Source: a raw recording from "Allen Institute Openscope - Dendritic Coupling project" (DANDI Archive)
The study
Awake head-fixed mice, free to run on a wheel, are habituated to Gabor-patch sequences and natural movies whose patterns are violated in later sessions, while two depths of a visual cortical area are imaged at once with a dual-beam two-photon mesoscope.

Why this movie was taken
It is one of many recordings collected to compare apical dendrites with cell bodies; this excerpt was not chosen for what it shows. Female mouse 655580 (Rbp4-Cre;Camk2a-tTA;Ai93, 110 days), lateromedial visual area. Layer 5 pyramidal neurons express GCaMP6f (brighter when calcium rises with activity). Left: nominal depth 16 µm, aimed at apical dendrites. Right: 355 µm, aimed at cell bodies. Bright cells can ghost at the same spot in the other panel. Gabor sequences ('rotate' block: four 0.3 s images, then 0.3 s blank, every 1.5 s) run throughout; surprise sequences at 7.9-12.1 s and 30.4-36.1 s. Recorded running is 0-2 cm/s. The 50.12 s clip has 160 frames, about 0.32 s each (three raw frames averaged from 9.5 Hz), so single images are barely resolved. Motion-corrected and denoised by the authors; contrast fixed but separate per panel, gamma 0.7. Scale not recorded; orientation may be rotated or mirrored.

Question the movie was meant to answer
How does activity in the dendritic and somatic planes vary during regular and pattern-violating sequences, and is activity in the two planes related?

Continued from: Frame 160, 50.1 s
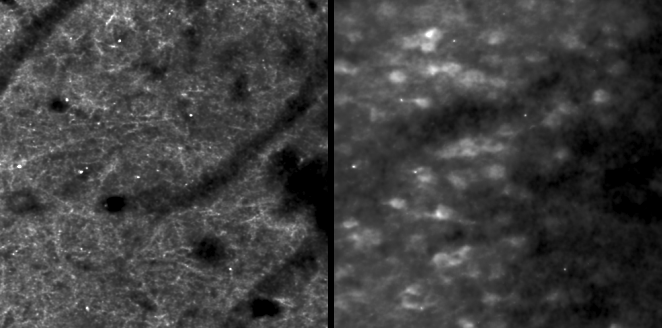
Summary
Layer 5 pyramidal neurons fire from deep somata, while their apical tufts receive input near the pia. Known links between the compartments are back-propagating spikes and dendritic calcium spikes. GCaMP6f showed sparse, brief activity passing between individual somata, usually rising within one to three frames and fading over about a second. Prominent somatic bursts came at 1.9, 6.0, 11.3-11.7 (two cells), 13.2, 16.7, 20.5, 22.7, 24.0 and 27.7-28.4 s. Scattered tuft branches fired together at 12.0 and again at 13.9 s, an extended arbor at 17.3-18.0 s, other branches at 18.3 and 19.2 s, a long dendrite at 26.5 s, and further pieces at 27.7, 29.6, 41.0 and 48.2 s. Under these events, the background of both planes rose and fell weakly together, partly at the 1.5 s sequence period. Activity was low from about 32 to 40 s. A broad rise at 40.3-40.7 s and dense firing at 41.6-42.9 s followed, with one more burst at 44.4 s and a last one at 48.5 s. Slow depth drift probably explains some lasting late changes.

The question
Partly. Across the whole clip, both planes carry a small fluorescence rhythm at the 1.5 s sequence period. It is larger in brighter tissue, appears in another Gabor recording of this mouse and not in its natural-movie recording, so it is probably a visual response. It was not larger in either surprise block. The first block contained the 11.3-11.7 s bursts; in the second the background sank to its minimum and only one soma clearly brightened. With two blocks, a weak or cell-specific surprise effect remains open. The planes' backgrounds are strongly correlated, though leakage between planes and neuropil could contribute. Individual somata and branches rose together at 13.9, 17.7, 18.3, 19.2, 26.5, 27.7, 41.0 and 48.2-48.5 s, compatible with coupling. Strong bursts at 6.0, 24.0 and 42.6 s had no clear tuft flare, as expected if some somatic events fade before the tuft (PMC6974354) or the tuft lies out of plane. Without traced cells, no pairing is proved.

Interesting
1. The cell below the shadowed cluster burst at 6.0, 11.7, 24.0 and 41.6 s, both inside and outside surprise, with different durations and no clear tuft partner. It may be intrinsically burst-prone or strongly driven. Confidence in repeated activity is high; the cause is unknown. Faster imaging over many trials, then targeted recording, would test this.

2. The same separated branches fired together at 12.0 and 13.9 s, favouring one tuft. In contrast, one soma flared with a large arbor at 17.7 s and with a different dendrite at 26.5 s, so a single coincidence is a poor guide to ownership. Confidence is high for both repeats, moderate for the one-tuft reading. Sparse labelling with volumetric reconstruction would settle it.

3. A lull of about eight seconds ended in a broad rise and dense firing just when the mouse moved slightly (averaging 1 cm/s over 40.0-42.5 s). This may reflect changing arousal, though chance and drift could contribute. Confidence is moderate for the pattern, low for the cause. Longer drift-corrected recordings with pupil, running and local field potential could test it.

